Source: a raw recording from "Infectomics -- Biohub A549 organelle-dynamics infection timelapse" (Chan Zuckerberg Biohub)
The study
The archive films live A549 human lung adenocarcinoma cells carrying fluorescent organelle reporters, uninfected or infected with Zika or Dengue virus, using label-free and light-sheet fluorescence microscopy. With this marker, nine uninfected fields (well A1) and nine Zika fields (MOI 5, well B1) were filmed.

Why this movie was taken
It is one uninfected control field (no virus or vehicle added), for comparison with the Zika well; it was not chosen for any event. Top panel: fluorescence, green = SEC61B (endoplasmic reticulum), magenta = mCherry viral infection sensor. From general knowledge, not the record, such sensors are anchored in the endoplasmic reticulum and move into the nucleus once the viral protease cuts them. Bottom panel: label-free phase of the same field, one plane. 55 frames, 30 min apart, from about 3 to 30 h after the other wells were infected; 0.186 µm per pixel. Fluorescence is a projection that may not span the whole cell depth, shown at gamma 0.7 with fixed contrast; the brightest parts can saturate. Bleaching, drift and focus are uncorrected. Fields of one well can overlap, so they are not independent replicates.

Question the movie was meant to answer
Without virus, how do the cells, their endoplasmic reticulum and the sensor signal look and behave over about 27 h?

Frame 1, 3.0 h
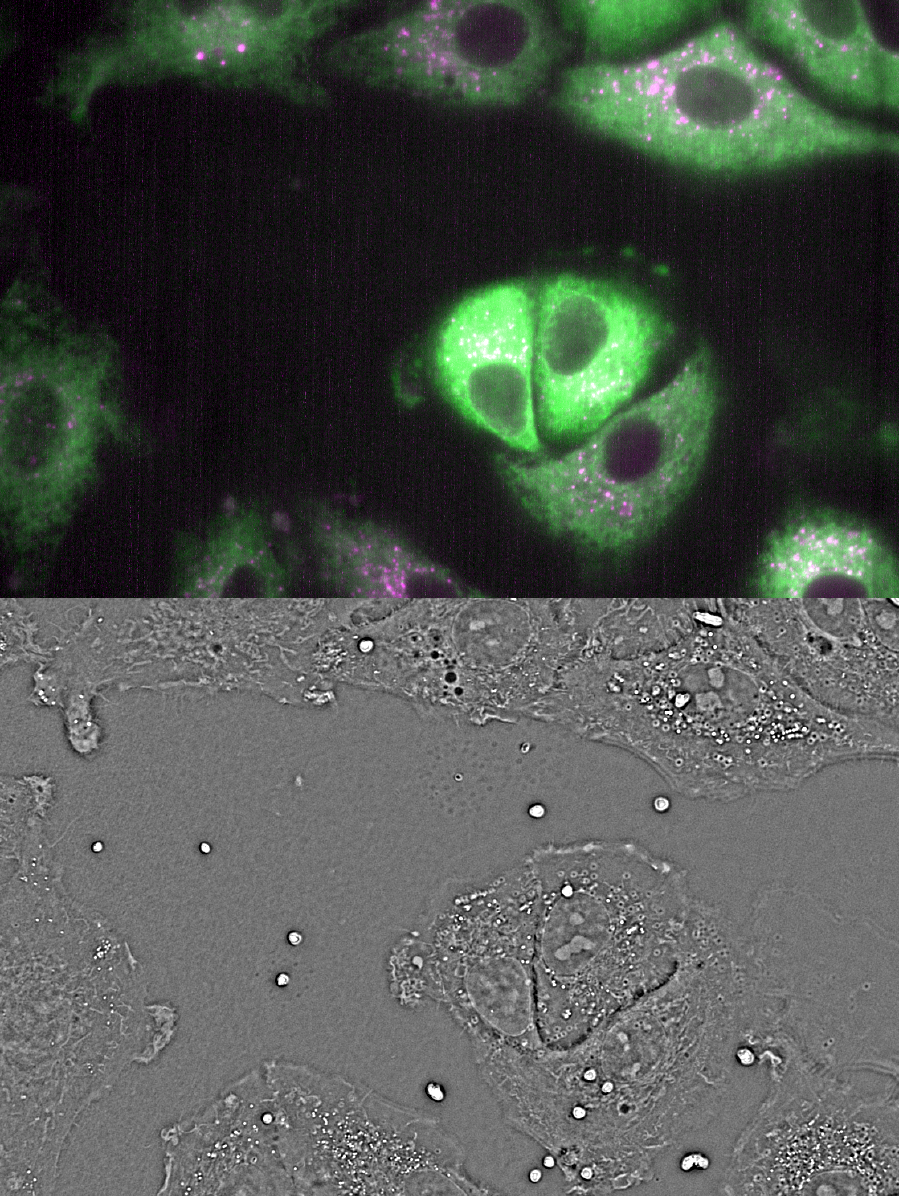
These A549 cells, an epithelial line from human lung adenocarcinoma, are interphase and adherent, and they grow as a subconfluent layer with open substrate between small groups. SEC61B belongs to the translocon that feeds new secretory and membrane proteins into the endoplasmic reticulum (ER), so its reporter outlines that organelle. The ER fills the cytoplasm densely around each nucleus, thins toward the margins and brightens as a nuclear envelope rim in one cell of the central trio. Two tightly apposed cells there carry far more reporter than their neighbour; they may be sisters, but expression also varies between cells in any reporter line.

The mCherry sensor should stay on ER membranes until a viral protease frees it to enter the nucleus. Here it sits mostly in cytoplasmic puncta near the nuclei, probably lysosomes or autophagic bodies, since mCherry resists acid degradation, though aggregates are possible. Some nuclei, including the dimmer cell's in the trio, hold a faint sensor haze, a baseline worth remembering because no virus is present.

Phase contrast shows nuclei with clear nucleoli, granule-rich cytoplasm and thin lamellae reaching beyond the bright ER, consistent with healthy, spread cells. The coming 27 h will test how much migration, division and sensor drift occurs without infection.

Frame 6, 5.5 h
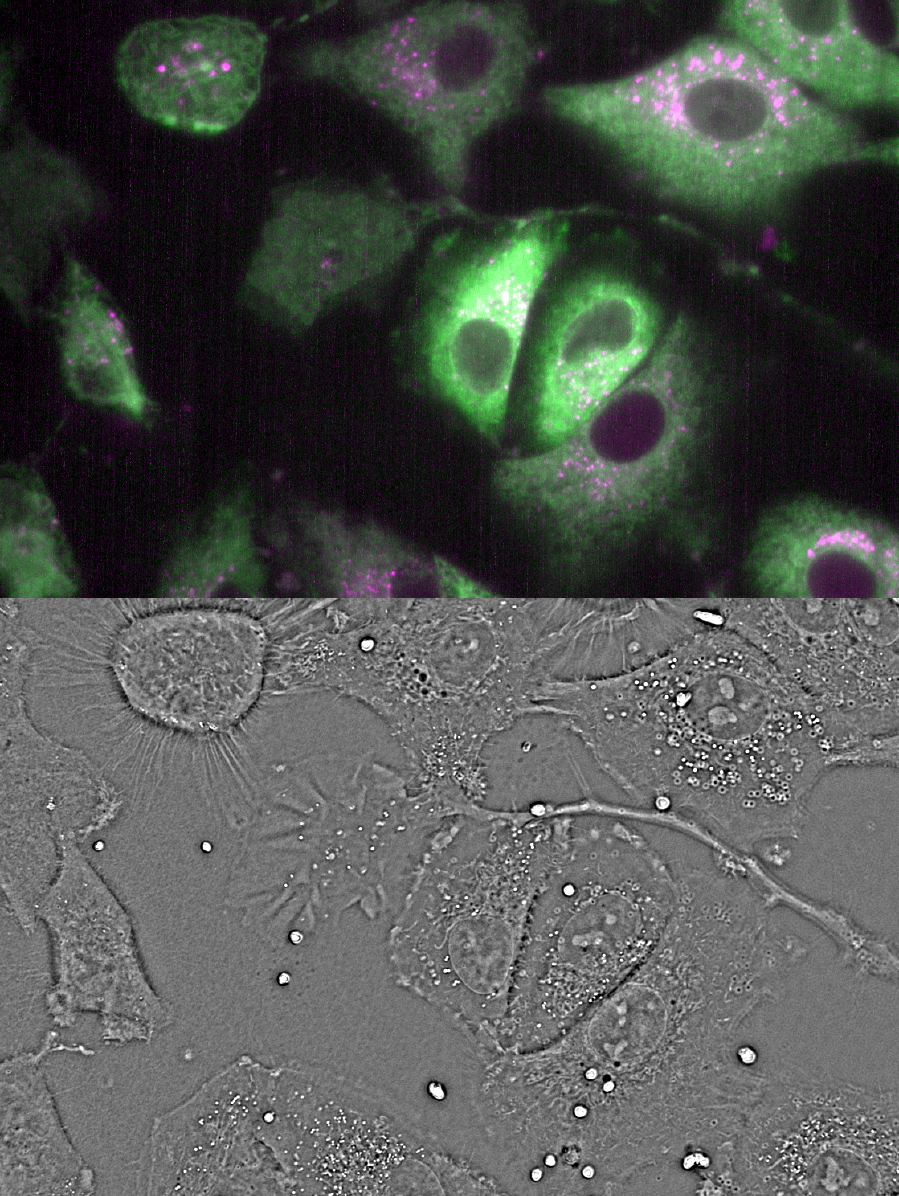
The uninfected cells are motile and several round up to divide. At the left margin, the large spread cell has been replaced by two rounded, ruffled bodies on retraction fibres at 4.0 h, and two small cells respread there by 5.0 h, so it probably divided, though the edge cuts the scene. The upper-left cell, flat at 5.0 h, has rounded up by 5.5 h, leaving radial retraction fibres on the substrate. Its nuclear outline is lost and its ER has coarsened toward the cortex, so it is probably entering mitosis, though chromosomes are unlabelled. The strongly SEC61B-positive cell at the upper edge also withdraws at 5.5 h and leaves retraction fibres, so it may be rounding out of view.

A weakly SEC61B-positive lamella sweeps past the bright pair, its front covering roughly 75 µm between 3.5 and 5.5 h, fastest at first. It ruffles beyond them on a long tether and shows no clear nucleus, so it may be the extension of a cell whose body lies elsewhere.

In the trio, one bright cell's nucleus became kidney-shaped, with ER and sensor puncta crowding its concave side, perhaps around the centrosome. The dim cell's nuclear sensor haze persists, supporting a virus-independent baseline.

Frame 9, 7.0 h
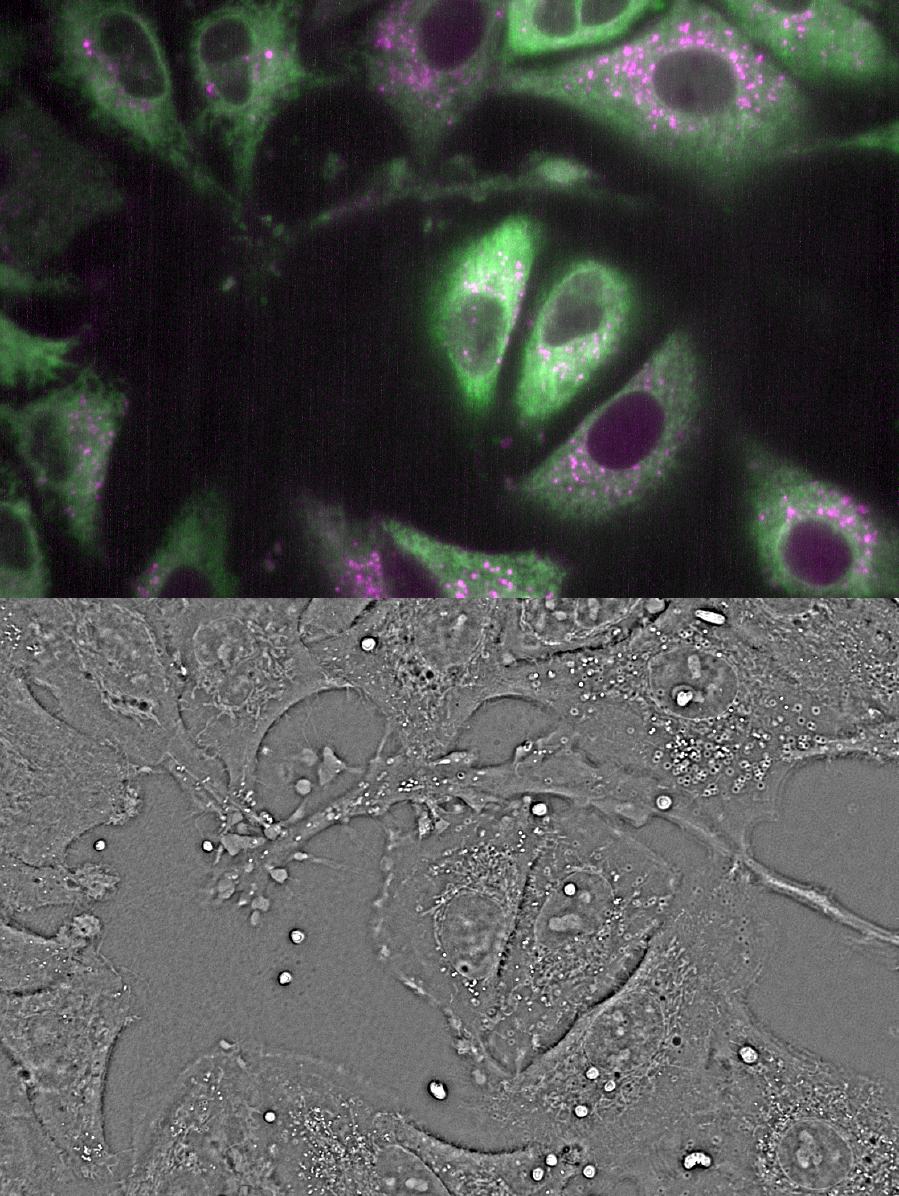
The rounded upper-left cell has divided, which confirms the mitosis suspected earlier. By 6.0 h two small daughters replace it, already sending out spiky protrusions. By 6.5 h both show ER rims around re-formed nuclei, and by 7.0 h they are flattened and polarised, so cytokinesis and respreading took about an hour. Each carries one or two large sensor puncta like the mother's, probably inherited.

The strongly SEC61B-positive cell at the upper edge, whose place held only retraction fibres at 5.5 h, respreads into view. It returns at 6.0 h as a ragged, compact front and by 6.5 h shows two nuclear profiles. It had probably rounded for mitosis just outside the field, and is now either two tightly apposed daughters or one cell that failed to complete cytokinesis.

The dim lamella has reversed, narrowing steadily to a strand with a shredded tip, probably because adhesions failed under contraction. It still shows no nucleus, as expected of a long extension from a cell elsewhere.

The indented nucleus in the bright pair has partly rounded, so that deformation was reversible. Nuclear sensor haze persists in the dim trio cell.

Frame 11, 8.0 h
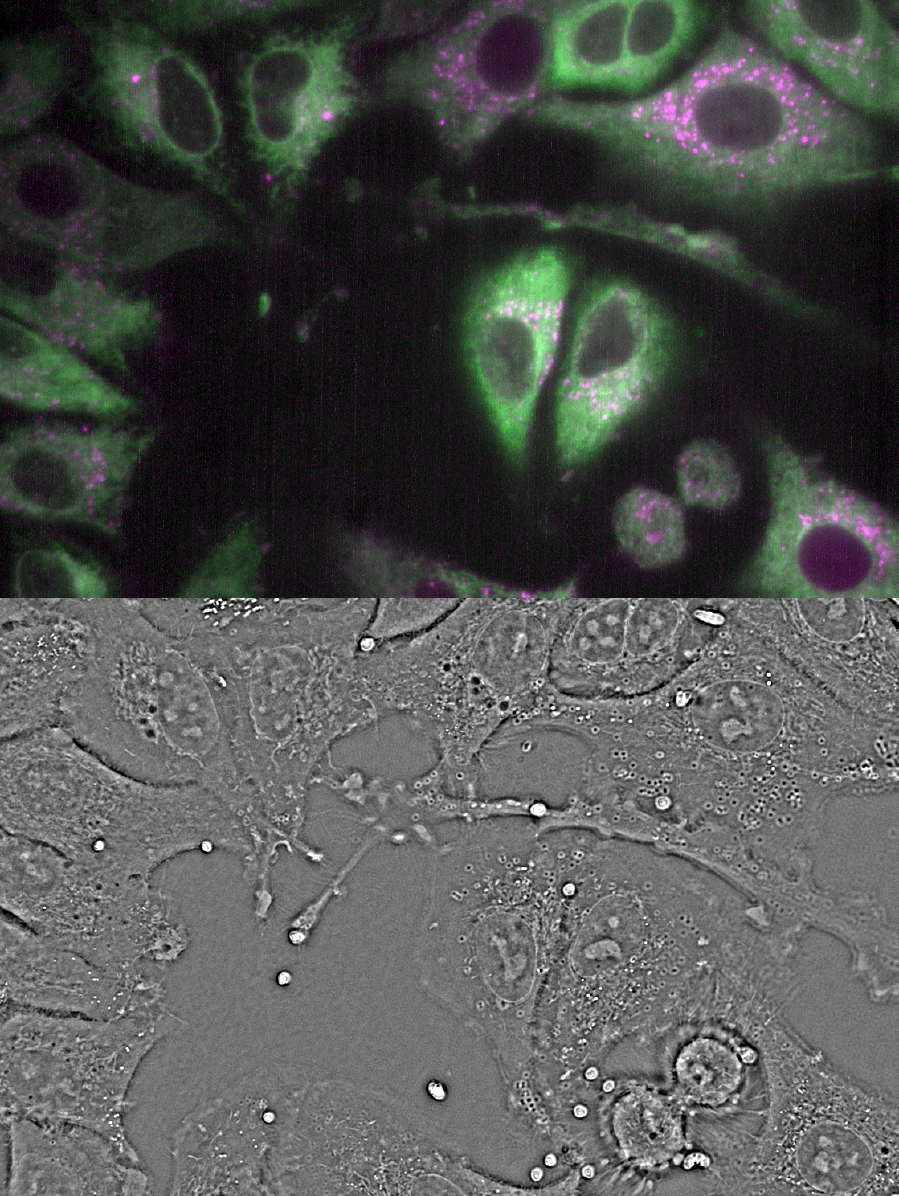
The dim trio cell has divided within an hour. At 7.0 h it still had an intact nucleus; by 7.5 h its margins had drawn in, leaving retraction fibres, and SEC61B-positive threads had entered the nuclear area, consistent with nuclear envelope breakdown. By 8.0 h it is two rounded daughters, still closely apposed and probably finishing cytokinesis.

Its nuclear sensor signal halved by 7.5 h, as expected if that pool was soluble and spilled into the cytoplasm, while the puncta survived and went to both daughters. If nuclear import restores the haze as they respread, the baseline signal will be a cycling soluble pool. Neighbouring interphase nuclei keep theirs.

The strongly SEC61B-positive upper cell still holds two nuclei within one outline, with only a thin ER-positive line between them, which favours binucleation, perhaps after failed cytokinesis. The strand's shredded end keeps retracting, trailing a thin tether. Most cells shift the same way by about 9 µm between 7.0 and 8.0 h, but this is a displacement of the whole field rather than coordinated migration, because the particles that stay put lie in the optical path and appear at the same places in other fields.

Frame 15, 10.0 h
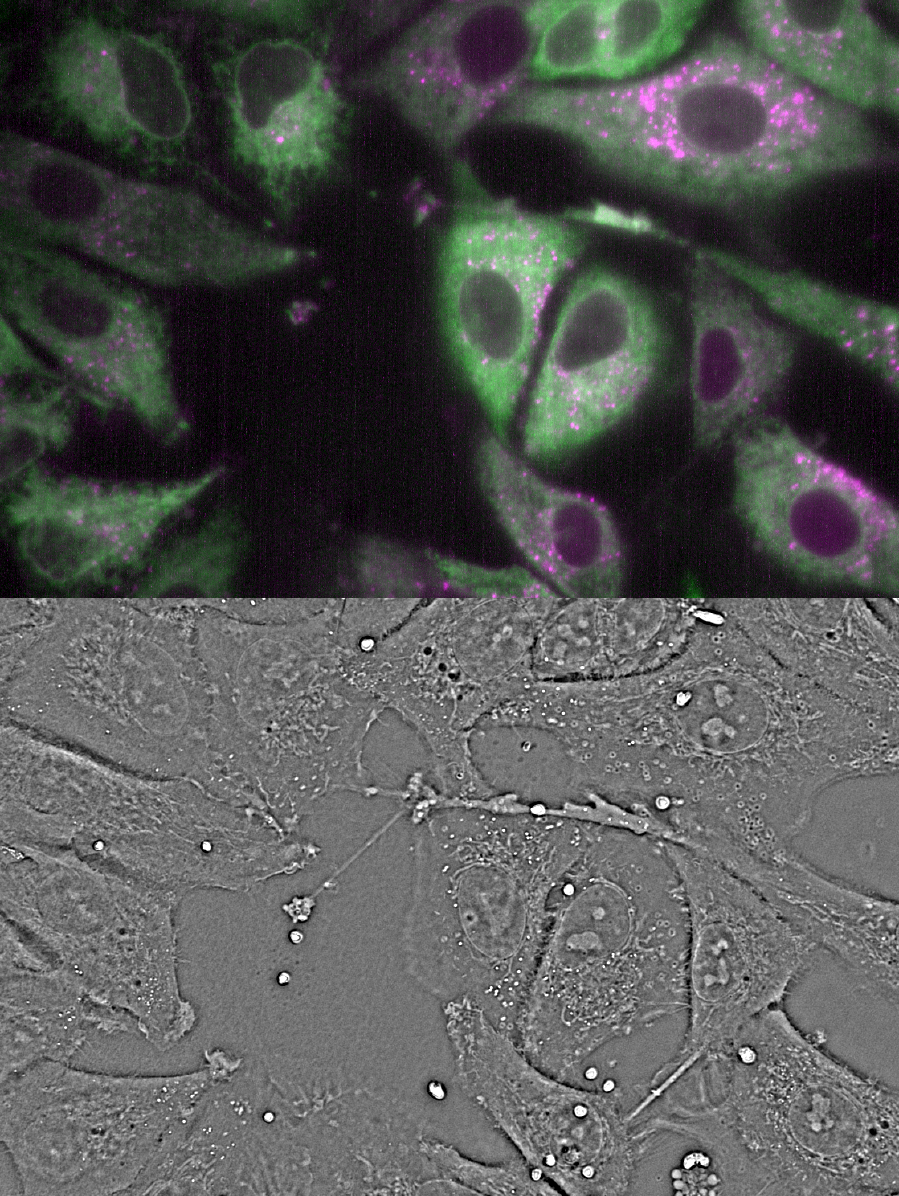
The two new daughters have re-entered interphase, and their nuclei have regained the sensor haze. Small, hazy nuclei were present by 8.5 h, already about as strong as the mother's nucleus, and they kept that level while enlarging through 10.0 h; the haze stands out more as the cytoplasm around it thins. This fits the predicted soluble pool, probably re-imported within about half an hour through new nuclear pores, and shows that nuclear mCherry can rise after division without virus. The puncta stayed cytoplasmic.

The daughters flattened within about 30 min and moved apart, yet a straight thread still lies between them at 10.0 h. It is probably the midbody bridge, so abscission may be unfinished although the cells have respread.

The strand swelled into SEC61B-rich blebs by 8.5 h, while a thicker, puncta-bearing part entered from its far end, supporting a cell body beyond the field. Its shredded tip and tether hold sensor-positive clumps, possibly fragments being shed. Left-margin cells keep extending pointed fronts into the gap. The bright pair's nucleus indented again at 8.5 h, then rounded.

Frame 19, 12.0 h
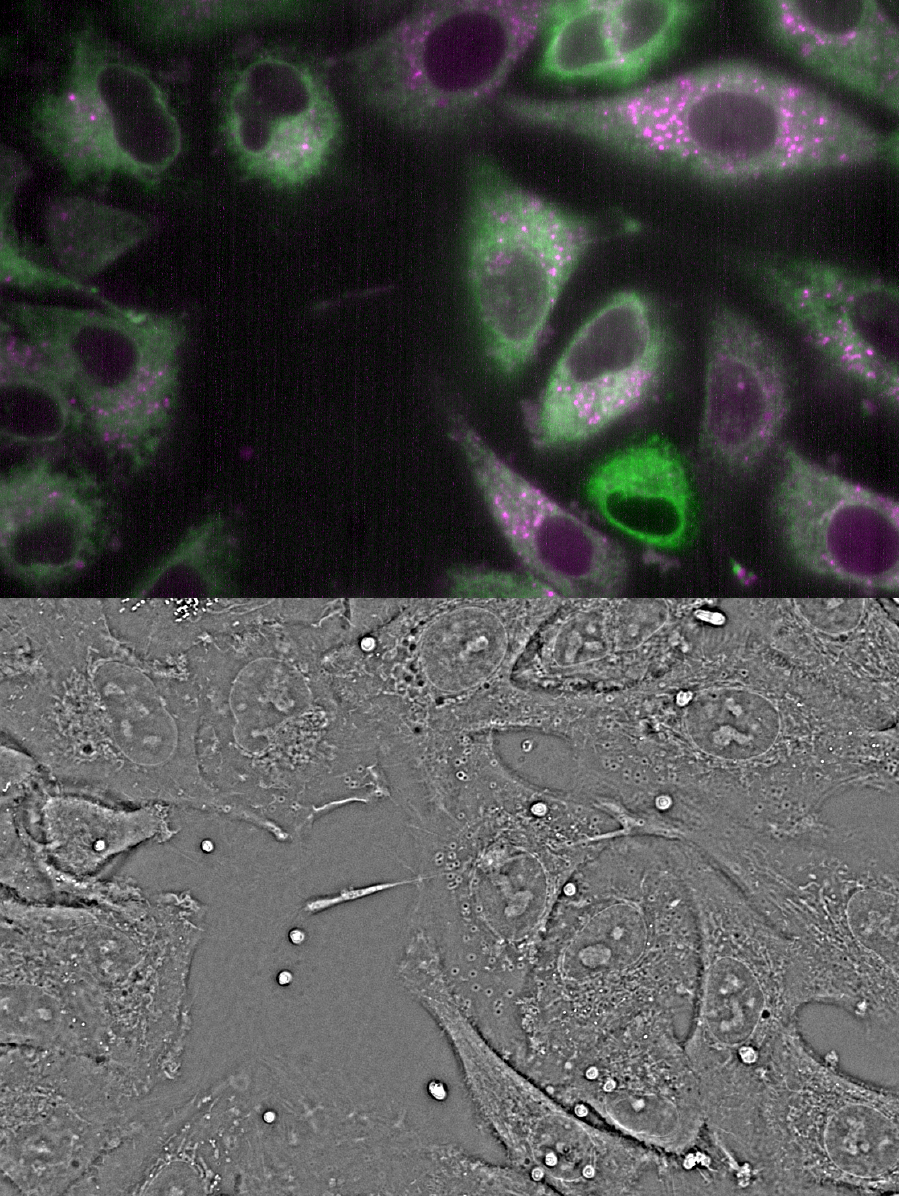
A newly arrived cell is migrating into the space between the two daughters of the dim trio cell. A narrow tip already at the lower edge broadened into an ER-rich front by 10.5 h, and its nucleus followed by 11.5 h. This cell is strongly SEC61B-positive but has almost no sensor puncta or nuclear haze, so it probably lost or silenced the sensor; such a cell could not report infection. The suspected midbody thread is no longer visible from 11.0 h, so abscission or masking by the newcomer are both possible, and the lower daughter has polarised with a long process.

Both daughters hold their nuclear haze within about 10% of its 10.0 h level. The upper one's only looks weaker because more ER signal now overlies its nucleus, so the baseline appears steady in early interphase.

The strand's outer end separated by 12.0 h as its bright swelling shrank. A nucleus has entered beside its base, supporting a long extension of one cell.

At the left margin, the dim spread cell retracted between 11.0 and 11.5 h. A rounded cell on retraction fibres, then small angular ones, suggest division, but the edge hides proof.

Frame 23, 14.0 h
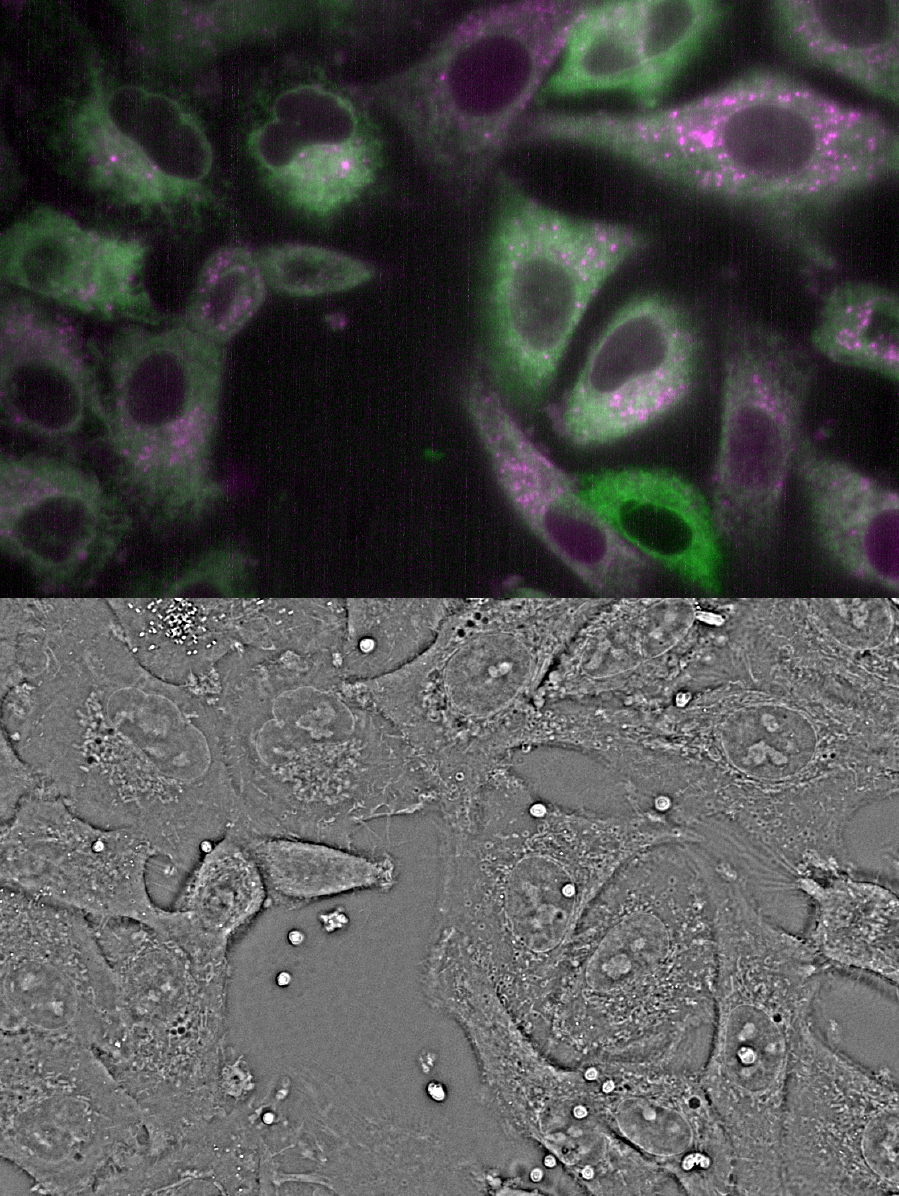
A cell at the right margin is probably in mitosis. It still had a hazy nucleus at 12.5 h, but by 13.5 h it had contracted, leaving retraction fibres, and SEC61B-positive membranes crossed the former nuclear area while puncta crowded outward. Its nuclear haze disappeared too, a second case consistent with a soluble sensor pool spilling at envelope breakdown. At 14.0 h the compact body is cut by the field edge, so division is unproven.

In the gap, the small angular cell extended rightward. By 13.0 h a small bulb led it, and this became a spindle-shaped body ahead of a rounder, puncta-bearing one. They may be sisters, although the front one's nucleus is too faint to exclude a cytoplasmic lobe.

The detached strand end collapsed into a sensor-positive clump by 12.5 h, as expected for a shed fragment. The sensor-poor newcomer flattened, still without haze. The upper-left sisters' nuclei became more lobed, with ER and granules filling their concave sides, possibly through cytoskeletal pressure.

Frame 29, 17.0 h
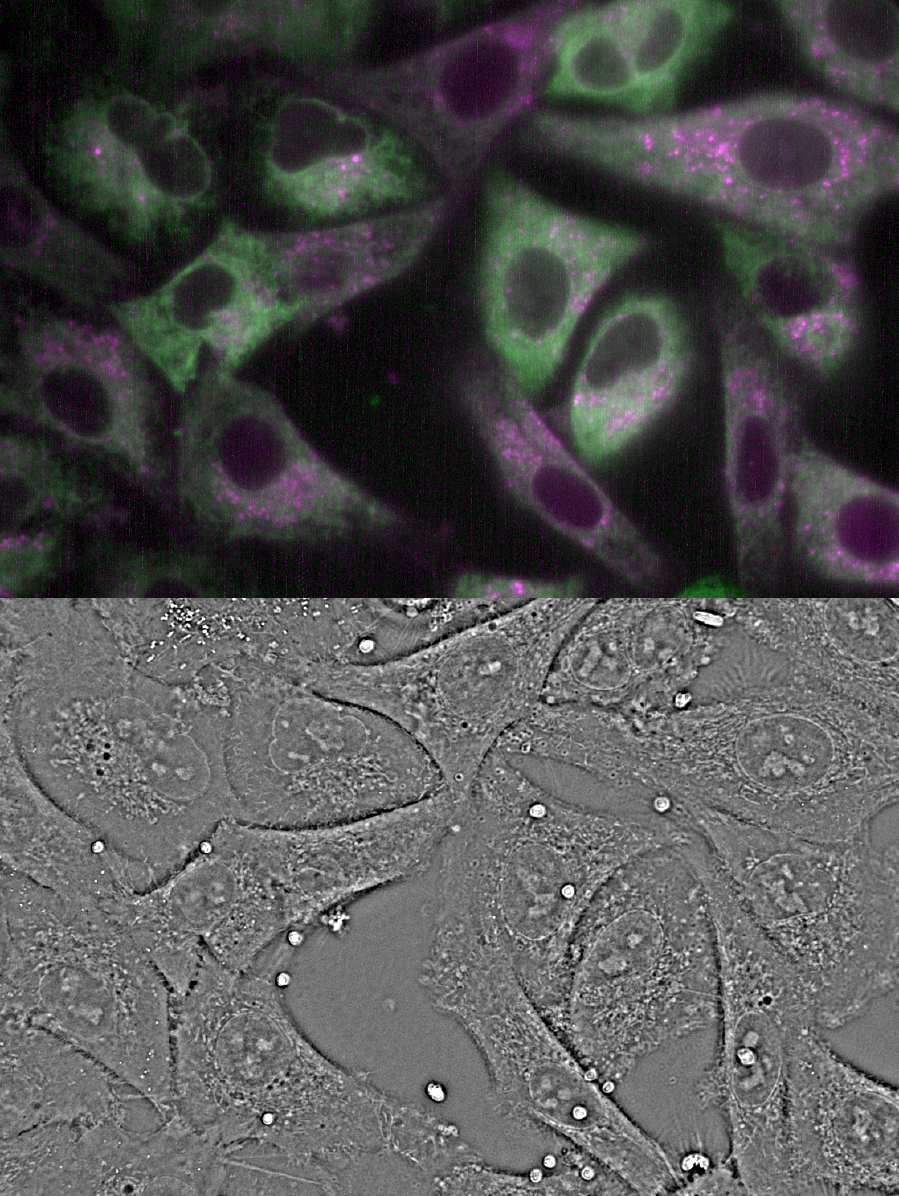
The right-margin cell has left mitosis, which supports division. No sister is visible, but at 14.5 h a straight thread runs from the cell toward the field edge, either a bridge to a sister beyond view or a retraction fibre. At 14.5 h it holds several separate ER-bounded compartments, probably chromosome groups enclosed in their own envelopes, though vacuoles are possible. It flattens by 15.0 h, and by 16.0 h a single, faintly hazy nucleus is clear, so sensor re-entry has occurred again without virus and the puncta again stayed cytoplasmic.

The left-hand cells are closing the gap. The spindle and rounder body became one spread cell with one nucleus by 15.5 h, so the spindle was probably its leading lobe, not a sister. The SEC61B-rich cell behind it followed, while the cell below carried its nucleus forward about 18 µm and spread across the lower gap. The sensor-poor newcomer migrated almost out of the field, leaving open substrate. The upper-left sister's nucleus is now deeply constricted, while the binucleate cell keeps both nuclei.

